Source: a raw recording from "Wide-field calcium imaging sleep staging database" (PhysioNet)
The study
A collection of GCaMP recordings from 12 mice at 16.81 Hz, with each 10 s epoch scored by the authors as wake, NREM, REM or artefact. As its title says, it was made for sleep staging from wide-field calcium imaging.

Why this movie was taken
It is one minute of one recording of many, from mouse Ms10, picked to hold a change of state if there was one, not for what it shows; it may be uneventful. The authors scored 0-30 s as awake and 30-60 s as NREM sleep. The whole dorsal cortex is viewed live, front apparently up; single cells are not resolved. Grey level reports processed GCaMP signal: mid-grey is baseline, white +4.2%, black -4.2%; outside the brain is black. The whole-brain mean appears to have been removed, so shared slow waves are hidden and regions can look opposed. The 504 frames cover 0-60 s (about 0.12 s each), each the mean of 2, enlarged 4-fold. One contrast is used throughout, set for this movie alone. No stimulus is mentioned; exact genotype and scale are not given.

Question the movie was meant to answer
How does the spatial pattern and timing of cortical calcium signal behave over this minute, and does it differ between the epochs scored as awake and as NREM sleep?

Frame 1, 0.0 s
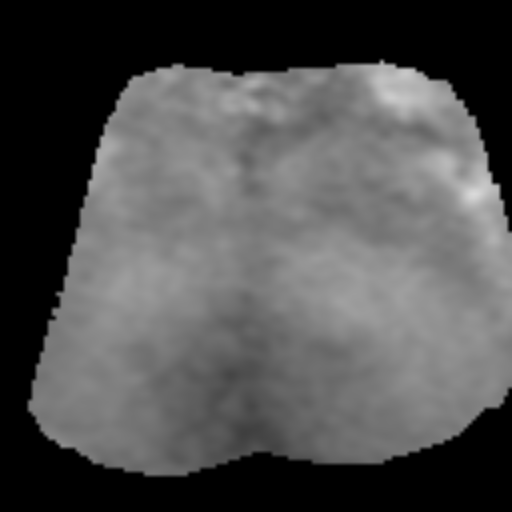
The dorsal cortex of a mouse is being watched through GCaMP, which brightens when calcium enters active cells. Frontal and motor areas lie anteriorly, somatosensory cortex laterally, retrosplenial cortex along the posterior midline and visual cortex beside it. Each point pools many cells and their processes, probably mostly neurons. In other work, waking cortex shows shifting, area-specific activity driven by movement, sensation and arousal, whereas in NREM sleep thalamocortical networks alternate between active and silent states, producing large slow waves. The recording asks whether this map changes as the mouse goes from scored wake to scored NREM. Because the shared signal has been removed, grey level shows each area's activity relative to the rest of cortex.

At the start, in scored wake, activity differs modestly between areas. Posterior midline cortex, probably retrosplenial, sits below the cortical mean on both sides, while parietal and lateral cortex is near or slightly above it. One hemisphere has stronger signal at its anterolateral edge and in a small lateral focus, perhaps in orofacial or whisker-related cortex; the other lacks an equal match. This could be local activity, but such edge signals, and the streaky frontal midline patch, could also come from vessels or movement. One frame cannot establish timing or behavioural state.

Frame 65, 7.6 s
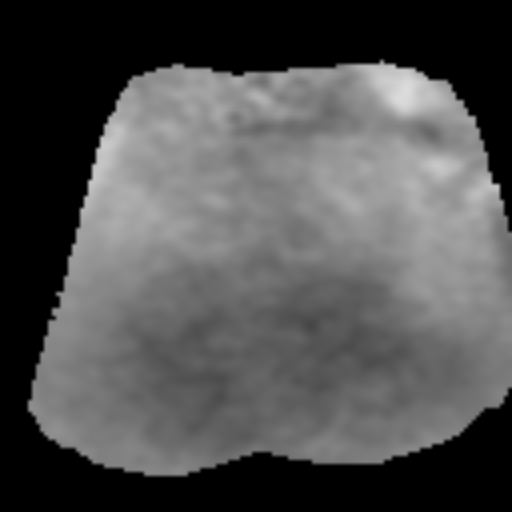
During scored wake, sensorimotor, parietal, retrosplenial and visual areas repeatedly shift their activity against one another, largely in both hemispheres together. Medial sensorimotor cortex falls about 0.7-1% below the mean around 2.4 s, then rises above it by 3.3 s. The posterior midline low meanwhile gives way to paired lows over probable parietal cortex; these are gone by 4.3-4.8 s, return by 6.2 s at about -1 to -1.4%, then broaden by 7.6 s across posterior cortex while anterior and lateral areas sit above the mean. Paired changes like these probably reflect callosal connections and shared thalamic or arousal input. With the mean removed, they could mean posterior quieting, anterior activation, or both; whisking or other movement is a possible cause but is not recorded here.

The hemispheres are not locked together: between 3.3 and 4.8 s one lateral parietal or posterior somatosensory region rises about 1.4% while its partner reaches only 0.4%. The anterolateral bright spots stay in place while the rest of the pattern changes, so a vessel or edge source now looks more likely than local orofacial activity.

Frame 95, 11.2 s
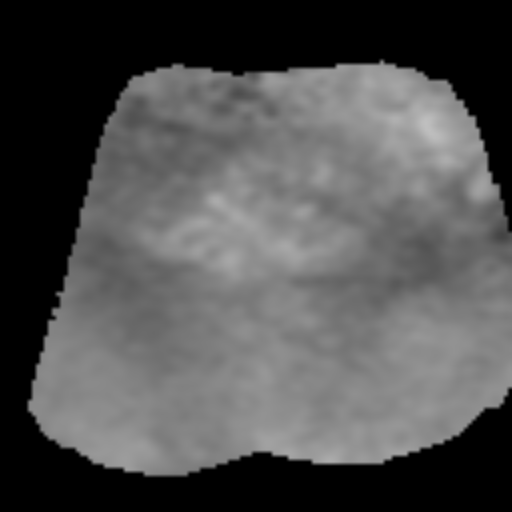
Still in scored wake, the cortex swaps its front-to-back contrast for one between medial and lateral areas. The posterior low holds until 8.2 s and fades by 9.4 s, and by 11.2 s visual and retrosplenial cortex sit near or slightly above the mean. Meanwhile a band on both sides of the midline, probably limb and trunk sensorimotor cortex, emerges faintly at 9.4 s and is clear from 10.2 s, while lateral somatosensory cortex, perhaps including whisker areas, falls about 1% below the mean. A postural or limb movement could drive this, with shared callosal or thalamic input pairing the sides, but behaviour is not shown; lateral quieting alone could also lift the band relatively. The band carries a fine mottling that recurs in the same place in other recordings of this mouse, so part of its brightness may be a fixed optical feature.

The hemispheres differ again: one parietal area dips focally at 10.0 s, and by 11.2 s frontal cortex is low mainly on the opposite side. The anterolateral signal surges at 10.0 s, within a frame of an abrupt jump in fine vessel-scale pattern across the cortex, so a brief brain movement is its likeliest cause; it then weakens and changes shape.

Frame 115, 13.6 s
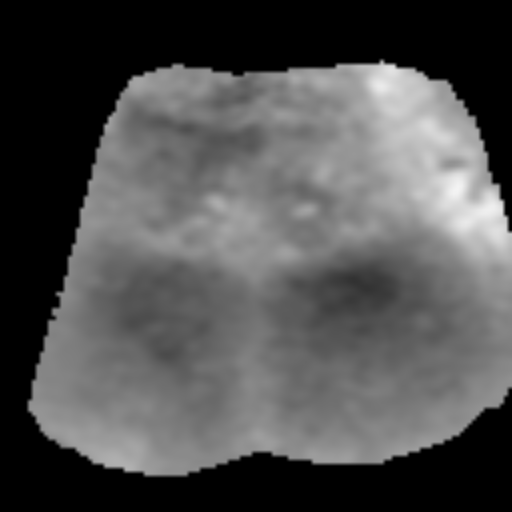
Posterior parietal cortex drops below the rest of cortex in both hemispheres as the medial sensorimotor band loses its lead, so scored wake is returning to the earlier front-to-back contrast. The band stays high through 12.8 s and weakens by 13.6 s. On one side, the low shifts over about two seconds from lateral somatosensory toward parietal cortex and deepens; its weaker partner becomes clear only at 13.2-13.6 s. This may be a spreading shift in network activity or two areas quieting in turn, while medial retrosplenial cortex stays near the mean.

The anterolateral edge of the stronger-sided hemisphere falls below the scale by 11.7 s, about 3% in one frame, with a sharp border, and recovers by 13.2 s. This is too abrupt and confined for ordinary cortical quieting. The same spot varies strongly in other recordings of this mouse, so a fixed window edge or vessel shifting with movement is likelier than a paw or whisker landing there. The strong rise afterward reaches lateral frontal cortex, so it could be movement-related activity, continued optical disturbance or a filtering rebound.

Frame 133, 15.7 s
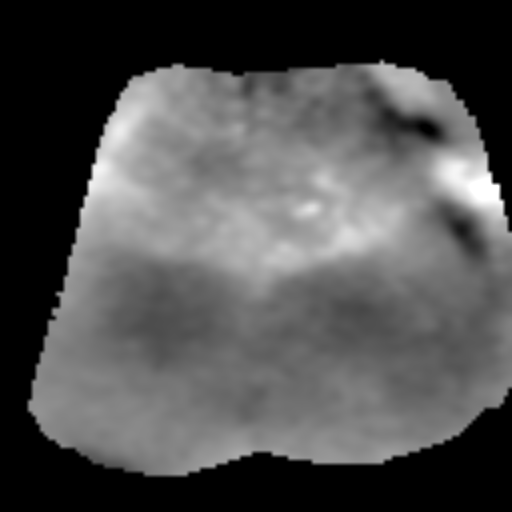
Scored-wake cortex holds its front-to-back contrast, but the two hemispheres become more alike. The stronger-sided parietal low deepens until about 14.0 s, then weakens and broadens laterally by 15.4 s, while its partner changes little, so the pair is better matched by 15.7 s. Medial retrosplenial cortex, near the mean until 15.4 s, then joins the posterior low. Medial and limb sensorimotor cortex rises just in front of it, with a clear border at parietal cortex. This probably reflects a new sensorimotor drive, though relative posterior quieting would look similar.

A movement may be that drive. Between 15.4 and 15.7 s, two narrow, very dark bars appear around the still-bright anterolateral edge, the opposite anterolateral edge brightens, and the fine vessel-scale pattern across the cortex jumps. The bars are too sharp and fast for neural silencing, and changes at both edges together fit the brain shifting under its window better than a paw or whisker on one side. Grooming or whisking could both cause this and activate sensorimotor cortex, but behaviour is not shown, and the edge signals should not be read as local activity.

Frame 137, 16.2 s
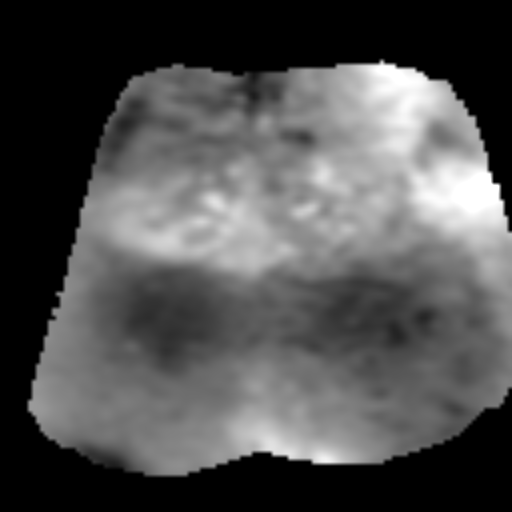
Sensorimotor cortex stands at its highest above the mean so far in both hemispheres, probably with a movement. The band in front of parietal cortex strengthens and widens laterally within 0.3 s, to about 1.5-2%, is strongest and most even at 16.0 s, then eases on the stronger-edged side by 16.2 s. Such a fast, paired rise fits motor commands plus limb and trunk feedback, but no behaviour is recorded. Parietal cortex deepens below the mean on both sides, mostly by 16.2 s, after the band has risen; mean removal could produce some of this. Posterior retrosplenial cortex, which had just joined the low, rises again, although the brightest part hugs the edge.

The fine flecks within the band are a fixed pattern, seen in the same places in other recordings of this mouse, and they have strengthened in step with the band's contrast against parietal cortex since about 10 s. Part of the broad band may therefore be optical too, from brain displacement or blood volume under a fixed vessel or bone feature. The anterolateral bars fade or change shape as brightness spreads there, while the opposite edge flips from bright to dark, again favouring movement artefact.

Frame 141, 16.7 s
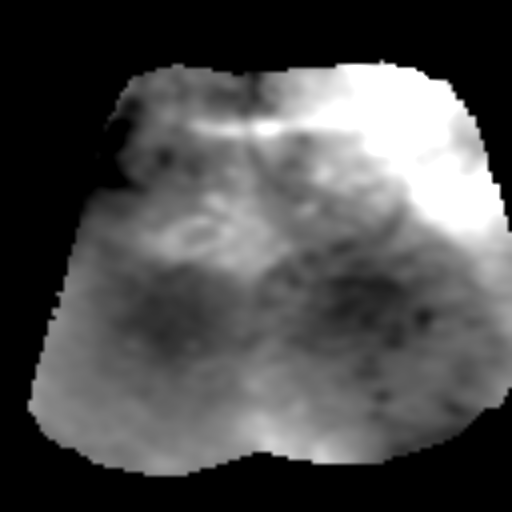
The sensorimotor response is already subsiding, about 0.7 s after its 16.0 s peak, as the probable movement continues or its optical effects grow. On the darker-edged side the band withdraws from lateral somatosensory cortex, which falls below the mean, toward medial limb cortex. On the other side its rear part fades and the parietal low reaches forward into it. A brief motor command and its sensory feedback, now declining, would explain this. The parietal lows persist, easing slightly on the darker-edged side, and posterior retrosplenial cortex stays relatively high, brightest at the edge.

Frontal cortex cannot be read reliably here. One anterolateral edge saturates and spreads across frontal cortex while the opposite edge drops off scale with a sharp border, and from 16.5 s a thin bright line crosses the midline, probably a displaced vein. Opposite changes at the two edges fit brain motion better than neural activity or a paw. Through the removed mean these extremes could lower the rest of cortex by only a few tenths of a percent, against a fall of 1-2% in the band, so mean removal explains little of its fade.

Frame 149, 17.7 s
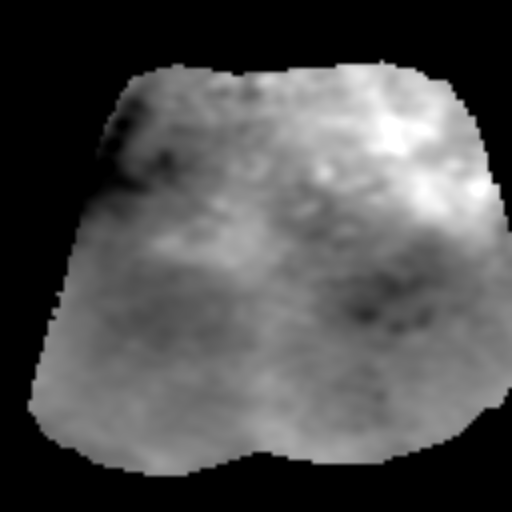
The sensorimotor response fades further but does not simply decay. On the darker-edged side, the medial limb band weakens to a faint patch by 17.3 s, re-forms by 17.5 s and eases slightly by 17.7 s. The parietal lows follow a similar course: both weaken by 17.1 s and deepen again by 17.5 s, then the stronger-edged side keeps the clearer, more lateral low. Renewed brain displacement is the likeliest cause: the fine vessel-scale pattern across the cortex makes its largest jump near 17.4 s, just as the band returns with the same oval texture. A second, smaller motor or sensory volley could accompany that movement, but this frame cannot separate it.

The larger edge disturbance is shrinking. The frontal line withdraws from across the midline and is gone by 17.7 s, dark vessel-like lines disappear, and the saturated edge shrinks, although the opposite edge stays dark. The bright posterior retrosplenial margin peaks near 16.8 s and fades alongside, so it probably belongs to the same displacement and not to a separate posterior network.

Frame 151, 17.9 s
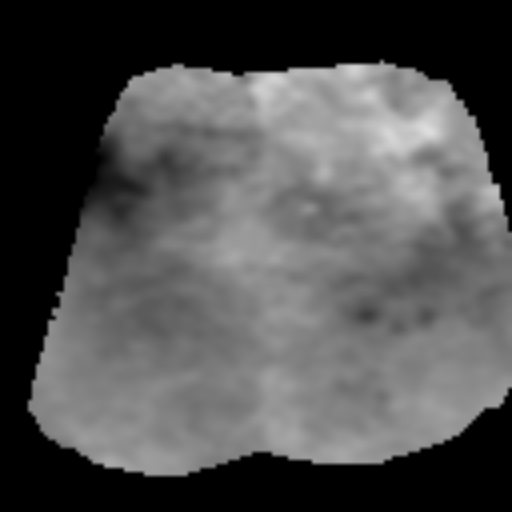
Cortex relaxes toward a more even pattern over about a quarter of a second, as the probable movement's last sensorimotor contrast fades. The medial limb band loses its lateral part and by 17.9 s is a soft patch beside the midline, while the parietal low in the same hemisphere eases only slightly. Declining motor drive and sensory feedback would explain this, with calcium clearance and GCaMP kinetics slowing the visible fall; loss of the fixed fine texture in the band shows that part of it is optical.

In the other hemisphere, the broad low weakens in parietal cortex and its darkest part lies farther forward and laterally, toward lateral somatosensory cortex. This could be a shift in relative quieting, but the retreating edge brightness may simply uncover it. The small dark spots left in parietal cortex stay fixed, so they are probably vessels.

The anterolateral edge is no longer saturated and the opposite frontal margin recovers, although its lateral edge remains dark. The edge signal drops by more than 2% in a single frame, faster than ordinary neural decay, so it may be swinging and not settling, and some of the flattening may be optical.

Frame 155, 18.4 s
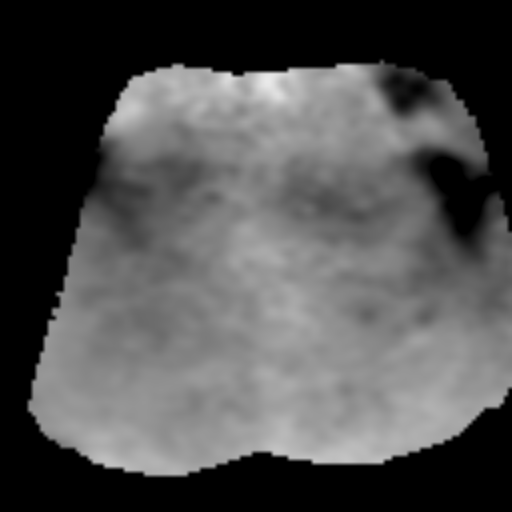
Posterior cortex loses its parietal contrast as the sensorimotor response ends. The parietal lows soften in both hemispheres until visual, retrosplenial and most parietal cortex lie near or slightly above the mean by 18.4 s, and the medial limb patch blends into its surroundings. The probable motor volley and its sensory feedback have faded. A paired low remains farther forward, probably in motor cortex; it sharpens near the midline on the formerly bright-edged side while easing laterally on the other. This could be relative motor quieting after movement, but two frames' growth beside an artefact is weak evidence.

The formerly bright anterolateral edge reverses within about 0.1 s: dark spots appear by 18.0 s, change little between 18.1 and 18.3 s, then merge off scale by 18.4 s. Such a sharp loss at a site that also darkens in other recordings of this mouse fits a window edge or vessel displaced by movement, or filter undershoot, not neural silencing. Mean removal lifts the rest of cortex by about 0.4% as this edge darkens, against a parietal rise of roughly 0.8-1.1%, so a good part of the posterior recovery may be artificial.

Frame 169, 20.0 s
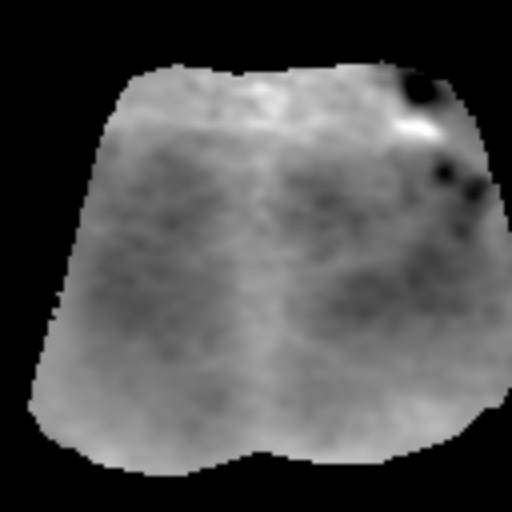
Sensorimotor cortex settles below the mean in both hemispheres, so the cortex now contrasts a lateral low with a higher midline and posterior margin. The paired motor low, which I called weak evidence at 18.4 s, persists and so looks more credible. On the formerly dark-edged side it extends back through somatosensory toward parietal cortex by 19.0-19.8 s; in the other hemisphere a separate lateral somatosensory low grows and reaches parietal cortex by 20.0 s. This probably reflects reduced motor drive and sensory feedback after movement, still within scored wake. The fading dark edges would lower everything else through mean removal, but by only about 0.2%, and should not spare the midline and visual cortex.

The midline strip could be cingulate and retrosplenial activity, but it overlies the sagittal sinus, so uncorrected blood-volume change is possible. The anterolateral dark patch shrinks until 19.8 s, then a sharp bright spot flashes beside it at 20.0 s, suggesting renewed movement or optical disturbance.

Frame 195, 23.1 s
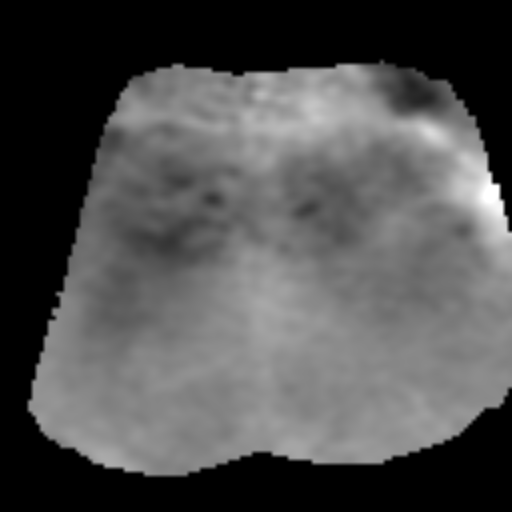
Cortex reorganises over about three seconds from a medial-lateral contrast to a front-to-back one, with motor cortex now low and posterior cortex near or slightly above the mean, roughly the reverse of the earlier wake pattern. The motor low is not just a remnant: medial sensorimotor cortex on the formerly dark-edged side deepens to about -1.7% by 21-22 s and stays there. The lateral somatosensory and parietal lows fade gradually from about 21.1 s, first in parietal cortex; by 23.1 s only the same side keeps a clear lateral remnant. Sensory and parietal areas may be recovering while motor drive stays reduced, still within scored wake, but relative posterior activation would look the same. The midline strip loses its distinctness as posterior neighbours rise and its anterior part dims, so it does not separate neural activity from sinus blood volume.

Small dark flecks sharpen within the motor lows from 22.1 s. They are the fixed fine pattern that was bright in the band at 16.0 s, now reversed, so displacement or slow blood volume probably adds to the low. The anterolateral dark spots vanish and return at the same places, as expected of fixed vessels or window features.

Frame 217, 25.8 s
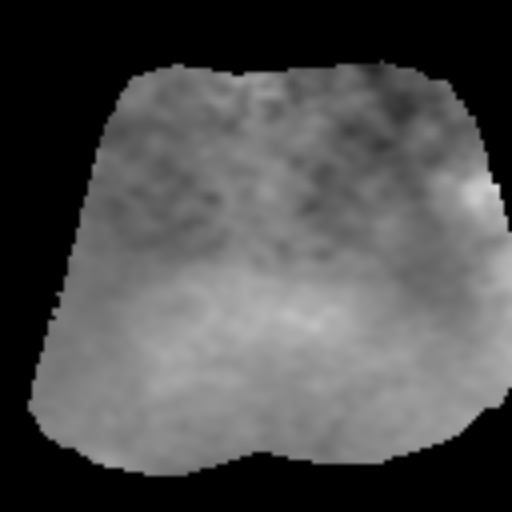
Retrosplenial and parietal cortex now rise together in both hemispheres, strengthening the front-to-back contrast late in scored wake. A broad dome spanning the midline emerges by 24.0 s, is strongest near 24.9 s, with its parietal part at about 1.7% on the edge-disturbed side, and eases only slightly by 25.8 s. Its front border with sensorimotor cortex is fairly sharp and lies on the same line as the earlier band's rear border; that line also recurs in other recordings of this mouse beside the fine mottling, so its sharpness may be a vessel or bone feature and not an edge of the active network. Shared callosal or thalamic input could recruit this posterior network as motor drive stays low. This alone does not show drowsiness.

Frontal cortex loses its lead and joins the motor low from about 24.5 s. On the bright-edged side the low deepens and extends anterolaterally, then breaks into patches; on the other it becomes shallower and more diffuse. The anterolateral edge saturates by 23.6 s and fades after 24.0 s, outlasted by the dome. Its fading should lift all cortex through mean removal, so the frontal fall is not explained by that. Whether the edge reflects blood flow or movement stays open.

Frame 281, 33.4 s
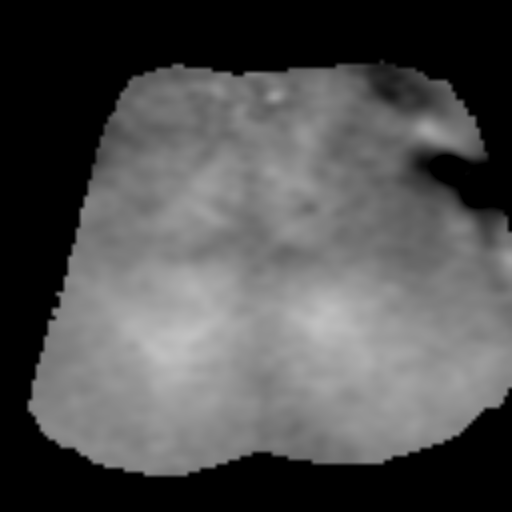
Parietal cortex stays above the cortical mean as the mouse passes from scored wake into scored NREM at 30 s, with no reversal of the map, but its lead strengthens at about the boundary. The shared dome resolves into paired highs: these are hinted at by 27.1 s, blur near 28.5 s as lateral parietal cortex rises too, and are clear from 29.6 s. They climb to about 1.6-2.2% near 31 s, the highest so far, then ease slightly. Retrosplenial cortex dips below the mean from 27.6 to 29.0 s, leaving a dark midline, rebounds to about 0.7% by 30.1 s and declines again toward the mean. Parietal networks may be coupling across hemispheres while retrosplenial activity follows its own course, though sinus blood volume could also shift the midline. The change begins just before the scored boundary, so it cannot be assigned to sleep; shared slow waves would be hidden anyway.

Motor cortex recovers toward the mean, leaving a weaker low just ahead of parietal cortex. The anterolateral edge turns from bright to dark by 29.0 s, holds near -2% and deepens off scale briefly around 33.4 s. It lifts the rest of cortex by only about 0.2%, too little to explain the parietal highs. That loss is optical, not neural silencing.

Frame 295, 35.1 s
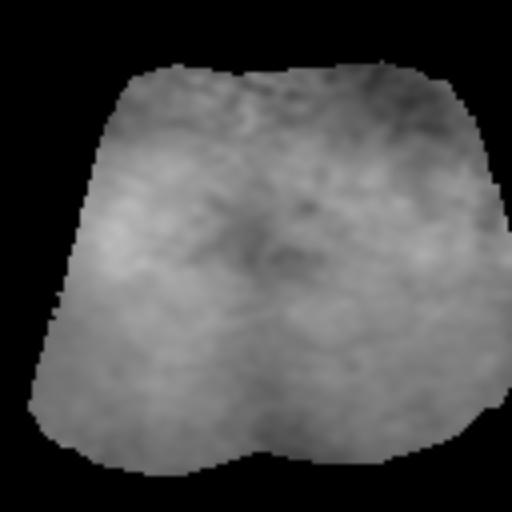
Activity in NREM-scored cortex shifts from parietal toward lateral somatosensory areas within about a second. The paired parietal highs hold until 34.4 s, then fade to under 1%. Lateral somatosensory cortex, perhaps including whisker areas, rises in both hemispheres from about 34.2 s and is strongest by 35.1 s, at nearly 1.8% opposite the edge disturbance and 0.9% on the other side. A strip along the midline between the sensorimotor areas stays low, with the frontal and posterior midline margins lower still by 35.1 s, while medial sensorimotor cortex to either side joins the rise. Thalamocortical groups may be entering active states at different times, leaving a regional remainder of a slow wave after mean removal. In other work, slow waves can travel across cortex, and they also occur in resting wakefulness (PMC5401891); no moving front is clear here, and scored wake showed similarly fast shifts.

The off-scale edge signal shrinks from 33.6 s and is largely gone by 34.5 s. Its loss would lower the rest of cortex by only about 0.1%, so it explains little of the parietal fade and none of the somatosensory rise.

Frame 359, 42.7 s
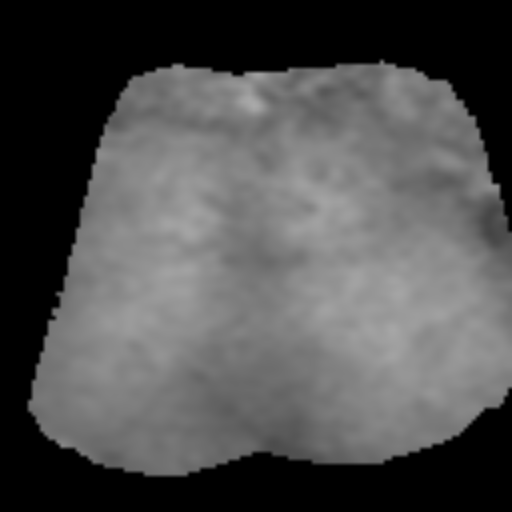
Parietal cortex regains its lead during scored NREM, as the brief lateral somatosensory rise gives way, but holds it only intermittently. Paired parietal highs are clear by 36.4 s and peak at 37.6-38.2 s near 1.4%. By 38.9 s one side has faded while the peak on the edge-disturbed side slides laterally. Between about 40.0 and 40.8 s parietal cortex falls near the mean and frontal and sensorimotor cortex rises, most on the other side. Parietal cortex then returns, strongest at 41.8 s, when the lateral part on the edge-disturbed side reaches 1.9%, and softens by 42.7 s. Callosal or shared thalamic input may recruit the pair, with local differences in when each side becomes active or silent. These could be regional remainders of slow waves; the sideways slide on one side is gradual, but its partner fades in place, and wake had similar pairing.

On the edge-disturbed side, frontal and lateral somatosensory cortex stays low from about 37.6 to 40.2 s, then recovers except at the margin, perhaps through local quieting or residual optical disturbance. Visual cortex dips mainly on the opposite side at 41.4 s, leaving a posterior midline low by 42.7 s, where sinus blood volume may contribute. Without off-scale edge signals, this stretch fits quiescence, but is not itself a sleep signature.

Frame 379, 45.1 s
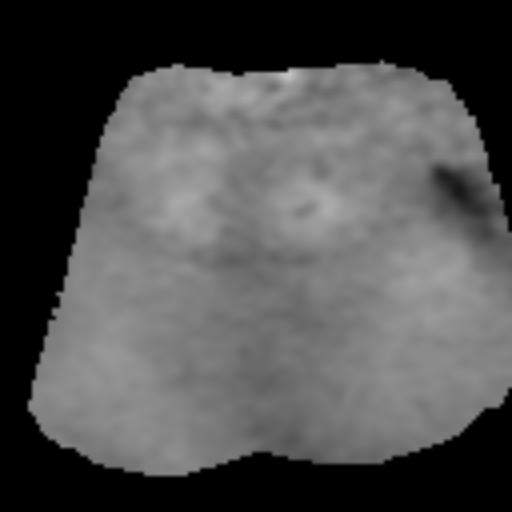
Medial sensorimotor cortex takes over from posterior cortex in both hemispheres, an abrupt change within scored NREM. Paired parietal highs stand near 1% at 43.2 s. Over the next second the highs move outward and back on both sides, reaching lateral posterior cortex by 44.3 s, while lateral somatosensory cortex drops below the mean. Within 0.4 s, paired patches in probable limb or motor cortex rise as midline parietal and retrosplenial cortex falls behind; they persist at 45.1 s, while the lateral lows ease.

Shared callosal or thalamic input may recruit cell groups in turn as a slow wave passes, its common part hidden. On the edge-disturbed side the lateral high then moves forward to lateral somatosensory cortex by 45.0 s, tracing a path from parietal through lateral posterior cortex. Its partner moves outward and back but does not clearly come forward, so travel on one side and separate areas activating in turn both remain possible.

A twitch or brief arousal is an alternative, because a sharp dark streak appears at the anterolateral edge by 45.0 s. It is probably optical and follows the medial rise, so mean removal cannot explain that rise. My reading of quiescence may no longer hold here.

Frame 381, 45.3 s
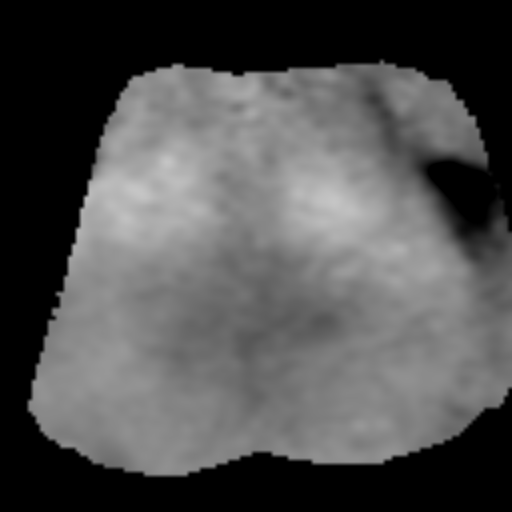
The sensorimotor cortex of both hemispheres is now strongly recruited. The paired medial patches brighten from about 0.6 to 1.3% within 0.3 s, and on both sides the rise spreads into lateral somatosensory cortex, reaching the cortical margin opposite the edge disturbance by 45.3 s. Midline parietal cortex falls from about -0.4 to -1.1%, while retrosplenial cortex stays near its earlier low. The map resembles that at 16.0 s in scored wake, but also the calmer sensorimotor-over-parietal map of 6-9 s, so it is a recurring arrangement and not specific to movement. Motor commands and limb feedback during a twitch or brief arousal could produce it within a 10 s epoch scored NREM; a slow wave recruiting these areas could too, and neither behaviour nor EEG is shown here. Unlike at 15.6-17.4 s, the fine vessel-scale pattern across the cortex does not jump, so any brain movement is small.

The anterolateral streak expands off scale by 45.2 s, and a thin dark line reaches into frontal cortex by 45.3 s, fitting a displaced vessel or window edge at the site disturbed before. Through mean removal it lifts the remaining cortex by only about 0.1%, so it explains neither the sensorimotor rise nor the parietal fall.

